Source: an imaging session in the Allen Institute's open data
# VIP cells in visual cortex slowly escape from some pictures and barely from others

VIP interneurons are best known for reporting the state of the animal: they become active when a mouse runs or is aroused. In the small patch of visual cortex described here, in a mouse that seldom stopped running, they depended far more on which picture was on the screen and how long it had been repeating. A new picture pushed them down. Four of the eight pictures then kept them close to silence. Under the other four they climbed back over ten to fifteen seconds, sometimes breaking into collective bursts, until the next change pushed them down again. They were at their most persistently active when the screen was blank.

## The cells and the experiment

VIP cells are inhibitory neurons named after vasoactive intestinal peptide. Other work has shown that they mainly inhibit somatostatin interneurons, which inhibit pyramidal cells and also inhibit the VIP cells in return. When the VIP side wins this contest, pyramidal cells are partly released from inhibition. In visual cortex, weak stimuli favour VIP cells, whereas high-contrast stimuli drive somatostatin cells and suppress many VIP cells (Millman et al., 2020, eLife).

This Allen Institute session followed 18 VIP cell bodies, 175 µm deep in the primary visual cortex of a five-month-old female mouse, using the calcium indicator GCaMP6f. For an hour, a natural picture flashed for a quarter of a second every three quarters of a second, with grey in between. The mouse earned water by licking when the picture changed. A few flashes were omitted at random. Five minutes of grey screen came before and after the task, and ten showings of a 30-second film ended the session.

The mouse ran most of the time. In the first 49 minutes she caught 94 of 176 changes and licked on 5 of 25 sham changes. After that she caught none of 62. The microscope's sensitivity jumped at that same point, and she sped up as if disturbed. The worst two minutes or so are left out and the rest is rescaled.

Activity below means fluorescence above a cell's quiet level, as a percentage of its resting brightness, averaged over the 18 cells unless stated otherwise. Values around 5% mean near silence.

The pictures were not those on which the mouse was trained, but she had seen them in seven earlier sessions. VIP cells are known to be driven by novel pictures and suppressed by familiar ones, ramping up in the gaps between them (Garrett et al., 2020, eLife). These cells already behaved in the familiar way. Twelve of the 18 ramped up before each flash, and the population turned downward about 50 ms after the picture appeared. Only two or three brightened after a change of picture, and reliably so only when the mouse licked.

## The cells agree on which pictures allow activity

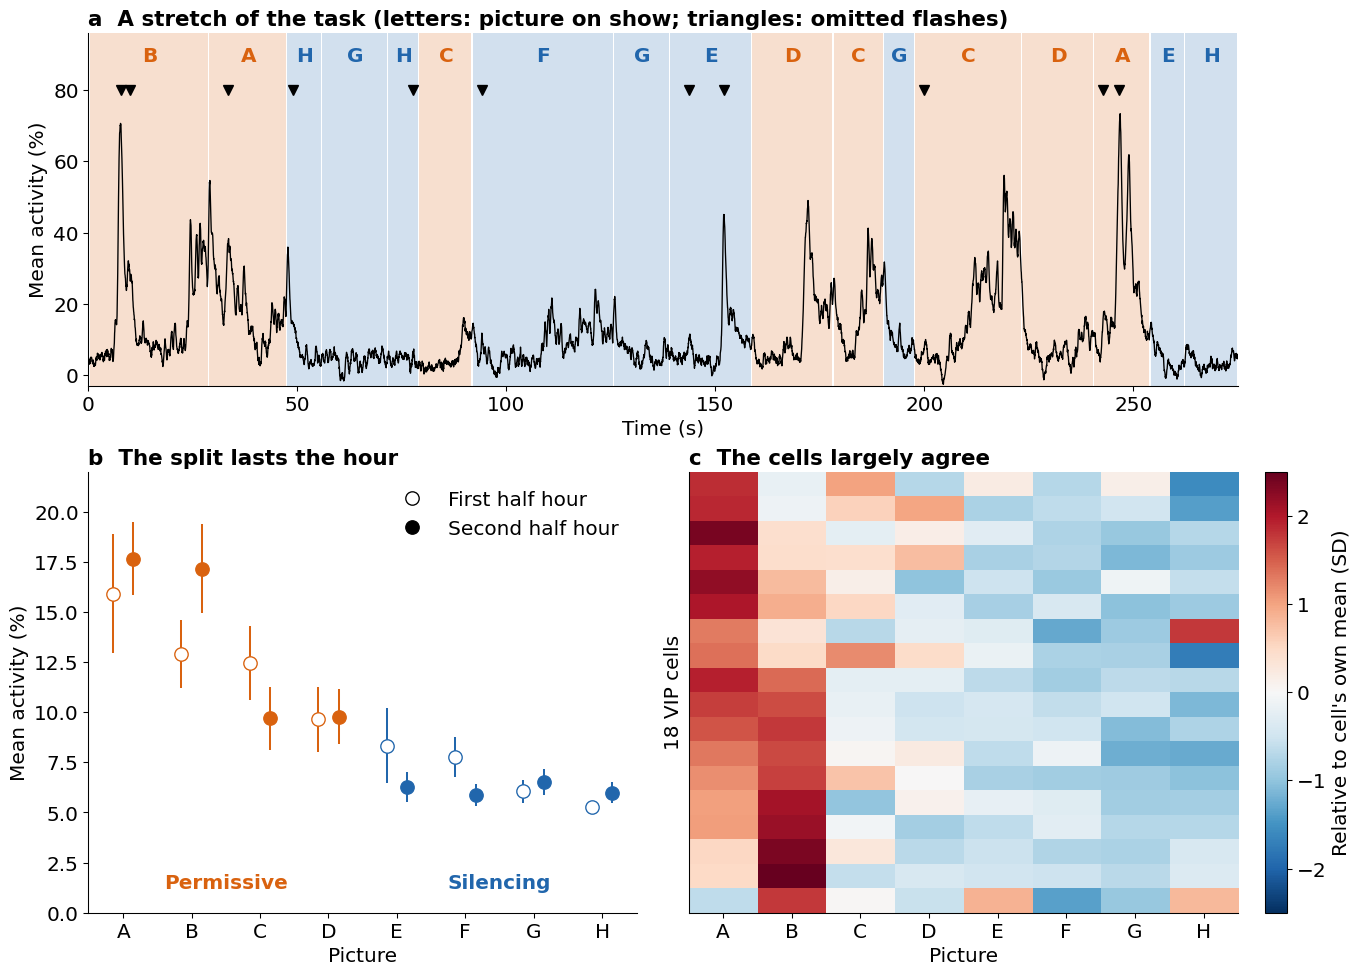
The pictures are lettered A to H by the activity they allowed in the first half hour. I call the top four permissive and the bottom four silencing, although the scale is graded and A and B ended well above C and D. The division was barely visible in the first five minutes. It held in the second half hour, which played no part in defining it: activity averaged 13.9% under permissive pictures and 6.1% under silencing ones. Because 6% is close to the floor, this understates the contrast. Across the hour, inferred calcium events, a rough stand-in for spikes, differed about tenfold.

Fifteen of the 18 cells distinguished the pictures more than shuffled labels could explain, and they largely made the same distinction. Seventeen were most active under A or B (panel c). Each cell's profile across the eight pictures was stable, with a median correlation of 0.77 between the two half hours. About half kept the same favourite, and those that switched all ended on A or B. Much of this stability was communal, since one cell's early profile also predicted a different cell's late profile, with a correlation of 0.56.

The mouse behaved alike under the two kinds of picture. She ran at 26.0 and 26.5 cm/s, licked equally often, and her pupil diameter differed by less than 1%. Picture identity and number of repeats together predicted 24% of the flash-to-flash variation in held-out data. Running and pupil size predicted less than 1%. Adding licking, reward, gaze, brain movement and elapsed time raised that to only 4 to 12%, depending on the model.

A likely explanation is that neighbouring VIP cells share a source of inhibition that pools over the same part of the visual field. Pictures with strong contrast at that spot would recruit somatostatin cells and silence the whole group, and pictures that are bland there would not. The pictures were not available for inspection, so this remains a guess. It predicts that a distant patch of cortex would sort the same eight pictures differently.

## Repetition frees the cells, and a change resets them

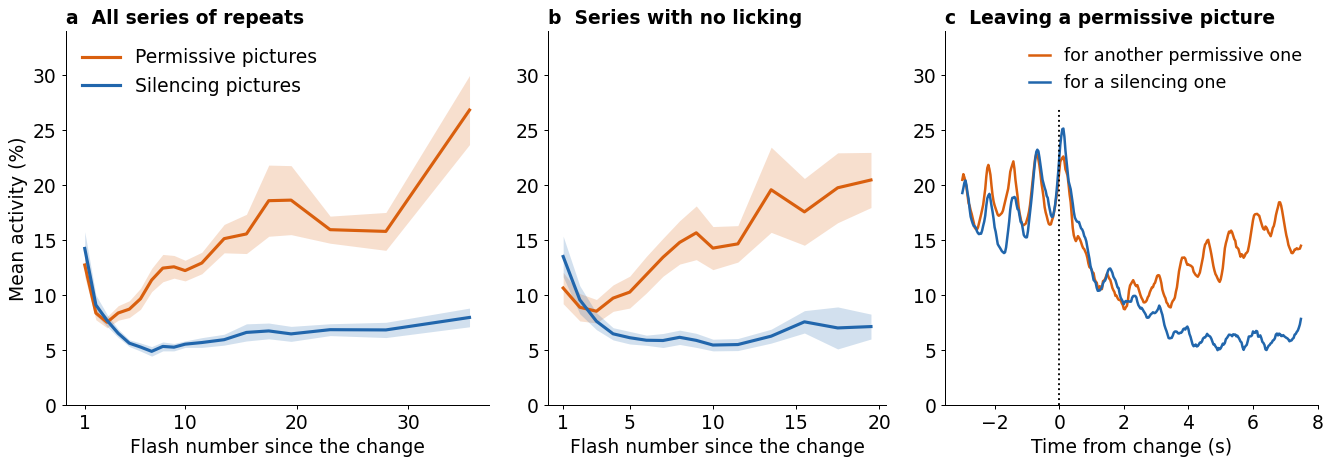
Most visual responses fade when a stimulus repeats. Under permissive pictures, VIP activity grew. It averaged 8.4% on the second to fourth flashes of a series and 15.1% on the eleventh to twentieth, rising in 70 of 88 series long enough to compare. Twelve cells showed the rise individually and one showed a decline. Activity doubled under A and B but gained only about two points under D. For the first three flashes the level was practically the same under both kinds of picture, so the cells' preference took several seconds to appear.

Silencing pictures also loosened their hold, but only slightly. Once activity left over from the previous picture had faded, the cells sat at 5.0% on the fifth to tenth flashes. Beyond the twentieth they reached 7.6%, rising in 27 of 34 long series. The two kinds of picture therefore seem to differ in degree.

The mouse usually stopped to drink after catching a change and then sped up again, which could mimic the large rise under permissive pictures. But she sped up after silencing pictures too. And in 20 permissive series with no licking and no consistent change in speed or pupil, mostly late in the hour, activity still rose from 10.0% to 17.4% (panel b). Nor was the rise just calcium piling up in the cells, because inferred events grew more than fourfold.

The most telling case is a change from one permissive picture to another (panel c). If each picture simply set its own level of activity, little should happen. Instead, activity fell from 18.6% to 11.0% within about two seconds, just as it did on a change to a silencing picture (18.4% to 11.3%). The fall was nearly as large on the 17 such changes that drew no lick. What the cells had gained under one picture did not transfer to the next.

This suggests that the suppression adapts, and does so in a pathway specific to the picture, although a general signal triggered by any change could also reset the cells. The pyramidal cells tuned to a picture, or their synapses onto inhibitory cells, may tire with repetition until a weak suppression no longer holds. A new picture would recruit fresh cells and restore it. Other work fits this idea: during a sustained high-contrast stimulus, somatostatin responses mostly decline while VIP responses grow (Heintz et al., 2022, Nature Communications). The present session adds that the growth can span many separate flashes, is large for only some pictures, and is erased by a change.

The build-up had no detectable benefit for the task. Across 167 changes while the mouse was working, activity just before the change separated hits from misses no better than chance.

## Collective bursts favour permissive pictures

The smooth average rise hides an uneven process. In single series the cells often stayed quiet for many flashes and then surged together, as in the example stretch in the first figure. Population activity crossed 50% on 50 occasions during the task. Twenty-three of these bursts followed an omitted flash. The other 27 had no such trigger, and a median of eight cells took part in each.

Twenty-five of those 27 bursts came under permissive pictures, which occupied only half of the time (shuffle probability below 0.001). In the second half hour alone the count was 14 of 15. The typical burst came late in a series, after about 20 flashes of the same picture. The imaged tissue barely moved during these events.

Eye movements may occasionally supply the spark. The two largest bursts, one just before the task ended and one during the film, each began within 0.7 seconds of a rapid gaze shift. The general case is weak, however. The 273 gaze shifts during the task had no average effect, and only 6 of the 27 bursts closely followed one, against about three expected by chance.

Mutual inhibition offers a plausible mechanism. Once suppression has weakened enough, a small push could let VIP cells inhibit their own inhibitors, and the advantage would feed on itself. The bursts were the top of a continuous range of activity, however, so they do not show that the circuit flips between two states.

## A missing flash releases the cells, more so as the hour passes

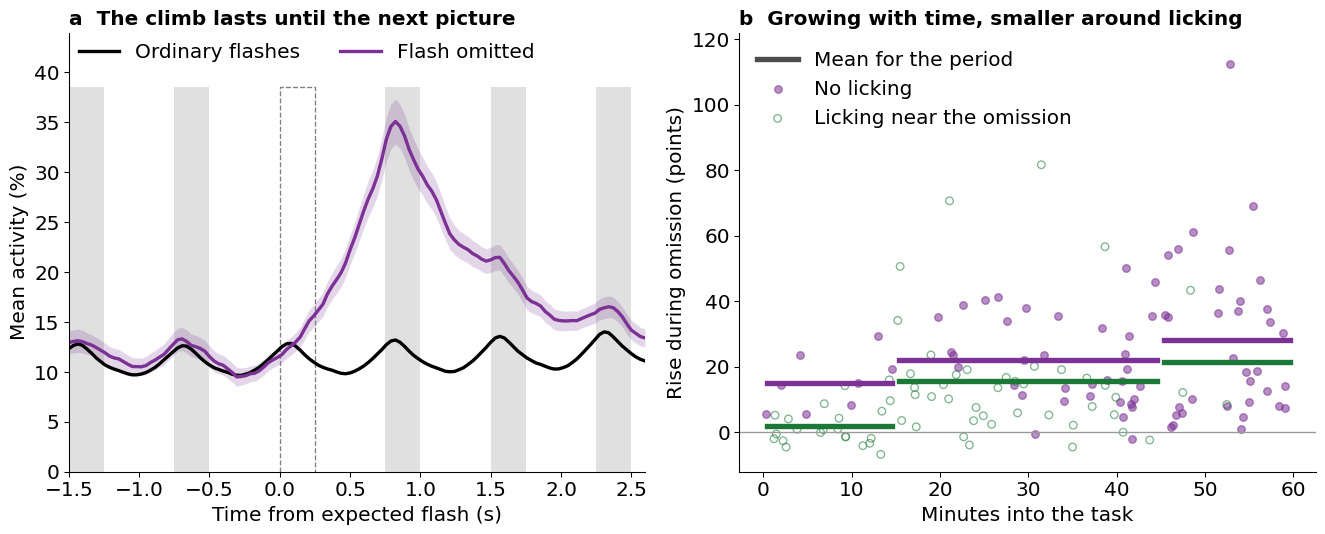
When a flash was omitted, the usual ramp carried on. Activity rose from 11% to 34% and turned only when the next picture arrived. Fifteen of the 18 cells took part. This is the standard result, and it need not signal surprise. Electrical recordings in the same task show cortical firing ramping straight through the moment of omission (Nitzan and Buzsáki, 2025, Science Advances), as a release from suppression would.

Even silencing pictures lost their grip in the longer gap. Measured over one flash cycle, the rise was 14 percentage points after them and 22 after permissive pictures. That difference is only marginally reliable, and earlier work found no information about the preceding picture in VIP omission responses (see Najafi et al., 2025, iScience). The picture's influence faded in proportion: inferred events differed less than twofold during omissions, against tenfold during ordinary flashes.

The omission response also grew over the hour, from 5 points in the first quarter hour to 19 in the middle half hour and 28 in the last quarter hour. Three cells responded reliably at first, and 15 in the middle period. Slow drift of the focus cannot be the whole cause, since the response tripled even in the cells that were getting dimmer.

Licking accounts for only part of this growth (panel b). Omissions with a lick close by produced 11 points and those without produced 25, but the mouse licked mostly early in the task. At matched times the gap was about 8 points, and allowing for licking removed only about a third of the growth. Around licks, the response rose from 2 points in the first quarter hour to 16 by mid-session. Without licks it averaged 15, 22 and 28 points in the three periods, although these responses were too scattered to establish a trend, and only eight came early.

The cells could therefore respond from the start, but gave almost nothing around the early bouts of licking. My guess is that stopping to lick withdraws an excitatory drive tied to movement, and that the cells' overall drive strengthens through the session. Licking, slowing, thirst and elapsed time are too entangled here to separate fully.

## A blank screen reveals a strong and variable drive

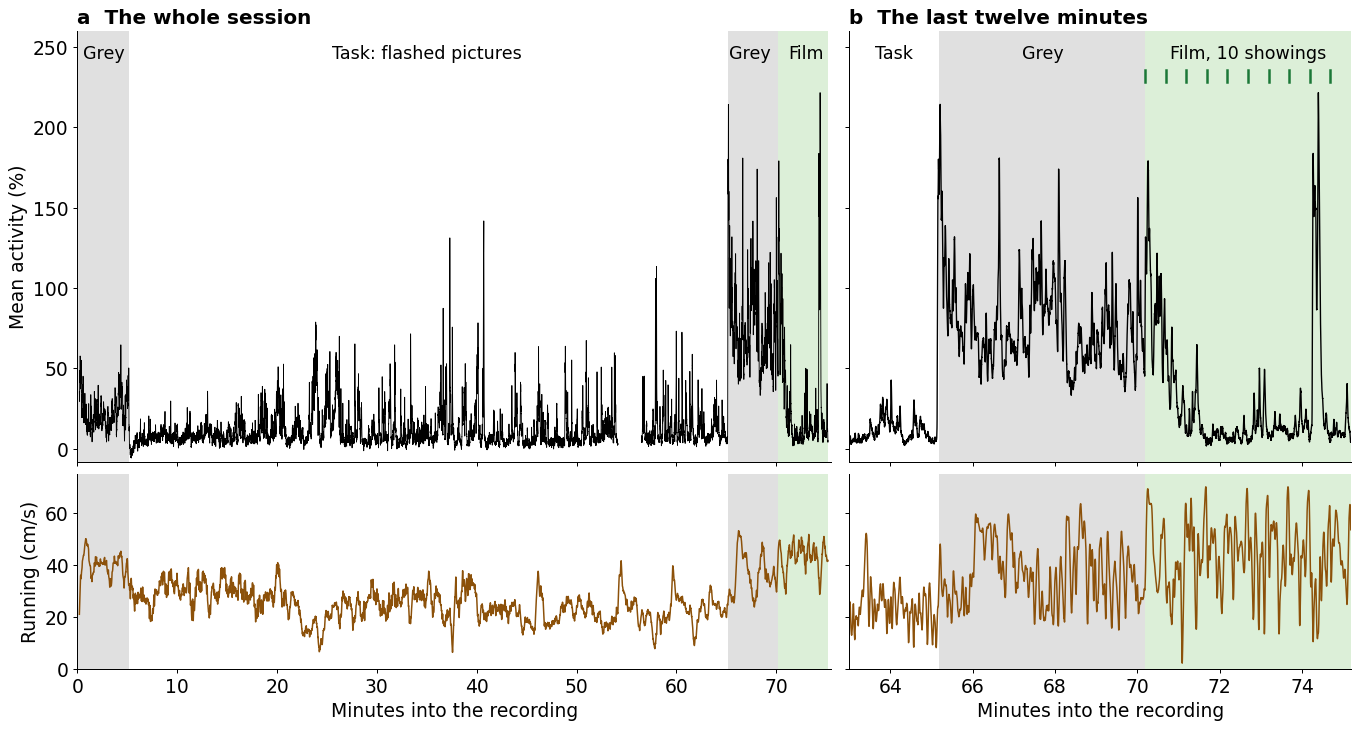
Without pictures, the population was active continuously. It averaged 22% on the opening grey screen, with about half of the cells taking part. When the flashes began, the cells gave one brief response and fell silent within about four seconds. On the closing grey screen they averaged 75%, against 11% in the last minutes of the task, and no minute of it averaged below 60%. Fourteen cells now took part, although two supplied about 40% of the signal. The opening surge was not caused by the blank screen, since it began about two seconds before the flashes ended.

The same blank screen thus produced about three times as much activity after the task as before it, although the mouse ran at similar speeds (40 cm/s before and 37 after). Drift of the focus may inflate this ratio considerably. The grey-screen excess over task levels grew about fourfold or more in cells that had brightened, but only 1.3 to 2.2-fold in the seven that had dimmed, depending on how resting brightness is judged. The pupil was 26% wider in the closing period, so greater arousal is one candidate cause of the remaining rise. A rebound from an hour of suppression is another.

Activity on the blank screen resembled activity in the task. Cells with larger omission responses were also more strongly released by the closing grey screen (rank correlation 0.60), partly because some cells gave larger signals in every condition. Pairs of cells that fluctuated together in the task tended to do so on grey as well, with a correlation of 0.50 between the two patterns of coupling. The coupling itself was modest, averaging 0.30 in the task and 0.20 on grey.

The simplest reading is that the ramp between flashes, the omission response and the blank-screen activity are one process given different amounts of time. A standing drive would lift the cells whenever visual suppression lapses.

## The film quiets the cells while the mouse runs fastest

The film did not suppress the cells at once. Activity averaged 95% during the first showing, then 36%, 18% and 8% during the next three. It stayed low afterwards, apart from brief flickers and a 13-second burst in the ninth showing. In the seven quiet showings the mouse ran at 46 cm/s, faster than in the task or on either grey screen. Yet activity averaged only about 10%, and 16 of the 18 cells were less active than on the preceding grey screen. Her pupil was at its widest, but the film appears to have been darker than the grey screen, so this need not mean arousal.

Running was therefore not enough to keep these cells active. This does not contradict the known effect of locomotion on VIP cells (Pakan et al., 2016, eLife), which a mouse that rarely rested tests poorly. A trace of that effect did appear in the task, and it too depended on the picture. Late in a permissive series, activity was 18% during running and 14% during stops. Under silencing pictures it was about 7% in both cases.

The film also limits the adaptation account. Repeating a still picture freed the cells over seconds, whereas repeating the film quieted them over a minute or two. A moving scene may keep recruiting fresh suppression, like an unending series of picture changes, but that does not explain why the first showing failed to suppress. The film's arrival may have excited the cells as novel pictures do, or the active state of the grey period may have been slow to collapse. The film began only once, so the session cannot decide.

## What the circuit seems to do

In this one field in one mouse, VIP cells largely shared their preferences. They were active when the screen was blank, when a gap ran long, or when certain pictures had repeated for many seconds. A change of picture returned them to a low level.

Somatostatin and pyramidal cells were not recorded, and suppression is inferred from falling calcium, so a loss of excitation could produce the same signs. If the known wiring applies, these cells would ease inhibition on nearby pyramidal cells when local visual input is absent, or weak and stale, and let it return as soon as something new arrives. That would make them a local control on cortical sensitivity, with the animal's state perhaps supplying the drive and the last several seconds of vision deciding how much of it gets through.

